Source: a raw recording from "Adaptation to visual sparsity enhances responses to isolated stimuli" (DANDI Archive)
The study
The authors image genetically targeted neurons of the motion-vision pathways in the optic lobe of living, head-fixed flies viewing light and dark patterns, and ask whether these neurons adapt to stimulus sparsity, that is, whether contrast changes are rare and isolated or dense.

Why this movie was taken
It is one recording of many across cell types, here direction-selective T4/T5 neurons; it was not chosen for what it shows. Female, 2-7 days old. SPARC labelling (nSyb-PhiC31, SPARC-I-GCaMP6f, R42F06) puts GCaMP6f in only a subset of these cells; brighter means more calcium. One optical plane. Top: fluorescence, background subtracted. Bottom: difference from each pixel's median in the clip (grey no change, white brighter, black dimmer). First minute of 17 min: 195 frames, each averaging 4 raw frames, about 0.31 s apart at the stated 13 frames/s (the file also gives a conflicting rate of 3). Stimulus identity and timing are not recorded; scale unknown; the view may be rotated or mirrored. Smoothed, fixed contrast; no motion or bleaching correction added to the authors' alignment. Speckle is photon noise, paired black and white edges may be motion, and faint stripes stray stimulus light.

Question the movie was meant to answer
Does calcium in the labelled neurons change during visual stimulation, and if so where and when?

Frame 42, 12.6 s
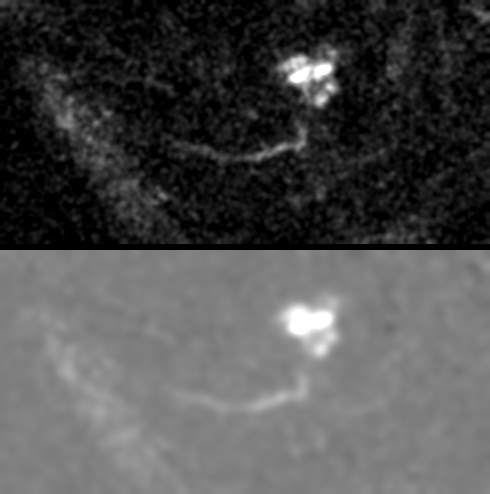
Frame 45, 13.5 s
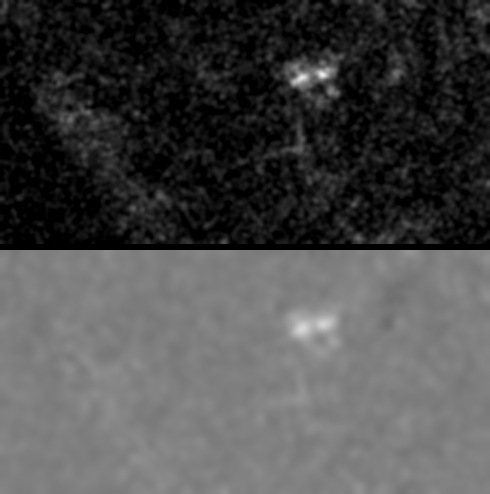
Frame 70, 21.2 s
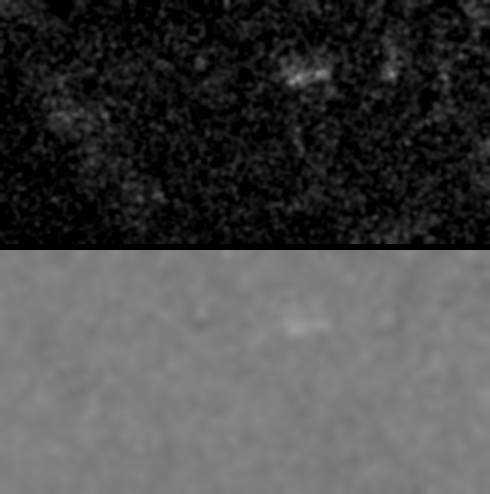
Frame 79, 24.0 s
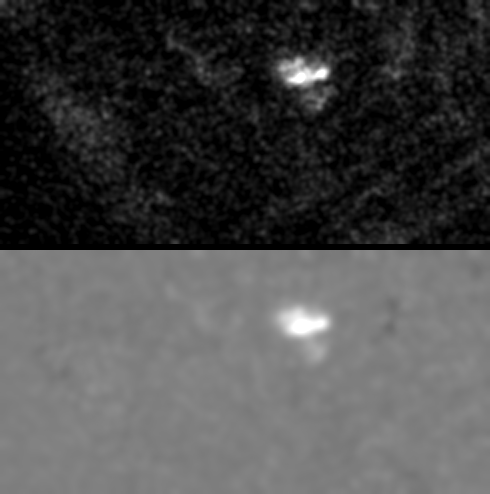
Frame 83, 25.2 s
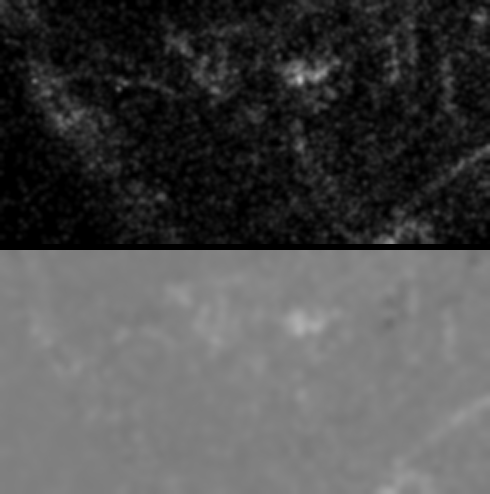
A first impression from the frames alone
The cluster surges in two modes: with lower lobe, curved neurite and edge neuropil, or largely without them. At 12.6 s the main varicosities, lower lobe, curved neurite and lower edge neuropil are all raised, and the neurite runs from below the cluster toward the edge. At 34.2 s the lobe is bright, the edge neuropil is raised and the neurite is faintly raised. At 23.7-24.0 s the main varicosities are intensely bright, but the lobe is dim and the neurite and edge stay dark. So lobe, neurite and edge tend to go together, while the main varicosities can fire without them. One reading is two overlapping terminals at one site, only one with its neurite and dendrites in this plane. Same-direction T4 and T5 axons are known to converge in the same lobula plate layer, so a T4/T5 pair is possible, as are two like cells or graded recruitment of one cell. Co-activation is seen; anatomy and identity are guesses.

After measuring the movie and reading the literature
One nerve-ending cluster, one oddly shaped flash
A bright knot of motion-sensing nerve endings in a fly's brain flashed three times in a minute, and one of the three flashes left part of the knot and its attached fibre dark, which suggests, from that single case, that endings of more than one cell overlap there.

The decisive tests cannot be run: there is no z-stack, no stimulus record, and only three surges of one cluster in the opened minute. Everything below rests on one exceptional surge out of three.

T4 and T5 cells sense motion and send axons to four lobula plate layers, each shared by T4 and T5 cells of one preferred direction. Even with sparse labelling, neighbouring terminals and passing fibres can coincide.

At near-equal left-varicosity rises (453, 425, 444 raw units at frames 42, 80, 112) the lower lobe rose by 207, 101 and 208 and the curved neurite by 114, 8 and 36. The odd second surge is real: the right blob and horn were nearly dark (0.19 and 0.13 of the upper-left varicosity, against 0.5-1.35 in the other two). Its map agrees with the third at r 0.47, well below the 0.84-0.94 typical of frames within a surge. Simple amplitude scaling, clipping and in-plane shift do not explain it, and landmarks do not suggest an exceptional focus change.

The original description needs correction. The 'lobe' is two blobs, one of which does join the second surge. Neurite and lobe are not tied. The edge leads the cluster and also brightens without it, and the neurite is not seen to reach the edge.

I favour overlapping processes of at least two cells, at about 65%. Supporting this, the first surge fits better as a sum of the other two maps, and a different fibre lights the stem late in the clip while the cluster is silent. Speaking against it, the reverse fits need no second source (weight 0), no surge shows the outer part without the core, the first and third surges are not clearly different in shape yet differ in neurite brightness, and my simulated null proved too strict and was withdrawn. One cell with separately activated branches remains possible. T4 versus T5 is untested.

Processing matters. Only one plane and the first of 17 minutes were seen. Averaging four raw frames can blend successive events and hide their order, smoothing spreads light by a few pixels, and fixed contrast clips the core. These could soften or mix footprints; they would not readily make the right blob and neurite vanish in one surge while the left core stays bright. Out-of-plane structure could hide any neurite of the second source.

Elsewhere, changing footprints appear in one of two other T4/T5 movies and in both dense Mi1 movies, a screen that cannot identify overlap. The nearest opened paper, PMC5047565, already shows direction-dependent, overlapping regions of T4/T5 terminals. What remains new is one anecdote, with a practical hint that an ROI around an apparent single terminal may mix sources.

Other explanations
1. One cell whose terminal branches and neurite are activated separately, or regenerative spread into the outer branches (about 25%). For: core always included; zero weights in reverse fits; neurite varies without lobe. Against: a 2-s surge left the curved neurite at 0.03±0.03 of reference.
2. Simple graded recruitment on one amplitude curve (about 3%). Against: right blob 381 at f113 with upper-left 181, versus 72 at f80 with upper-left 340.
3. Motion or brief focus change (about 6%). For: apparent shifts up to about 2 display px (about 1 raw px) in surges, and landmarks are dim by 10-13% at one reference site in e1 and e2. Against: a shift search raises e2-e3 only from 0.52 to 0.54; landmark correlations in all three surges lie inside the 5-95% quiet-frame range; resting footprint stable, r 0.96-0.99.
4. Display clipping or noise (about 1%). Against: never-clipped pixels agree.
Separate question: edge neuropil as this cell's dendrites (about 15%). Edge leads, also fires without the cluster, and in e3 rises with another neurite. A moving stimulus crossing many cells' dendrites is simpler, but untested.

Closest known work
Nearest: PMC5047565 (opened): calcium imaging of T4/T5 axon terminals, where different motion directions activate overlapping but distinct regions. Same: stimulus-dependent footprints among these terminals. Differs: population label. Left as new: only a single example at one sparsely labelled cluster with a neurite in view.
PMC6797552 (opened): EM; T4 has a separate cell-body fibre and axon, LPi3-4 collects from multiple T4 and T5 terminals. Predicts crossing fibres; no imaging.
PMC6338461 (opened): T4a-d and T5a-d project to four strata. Permits overlap; no activity.
PMC5582866 (opened): T4/T5 imaging with hand-drawn ROIs, separating T4 from T5 by light-on and light-off responses; no within-cluster footprints.
PMC4496578 (opened): the passages returned were not useful.
All ten searches were used; none found this exact observation.

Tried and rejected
Simulated single-footprint null: withdrawn as a significance test because it rejects interleaved frames of the same surge. Whole-cluster correlation with clipped pixels: too forgiving. NMF: two components 83.5% vs one 78.1%, three 85.0%, but only three surges, so not counted as evidence of cells. An 18-px core window: smaller difference, e2-e3 r 0.70, since the difference lies in the outskirts. Landmark registration: biased by activity, replaced by a shift search. Footprint screen in other movies: fires in dense Mi1 labelling too. Kinetics as T4/T5 evidence: not used, stimulus timing missing.

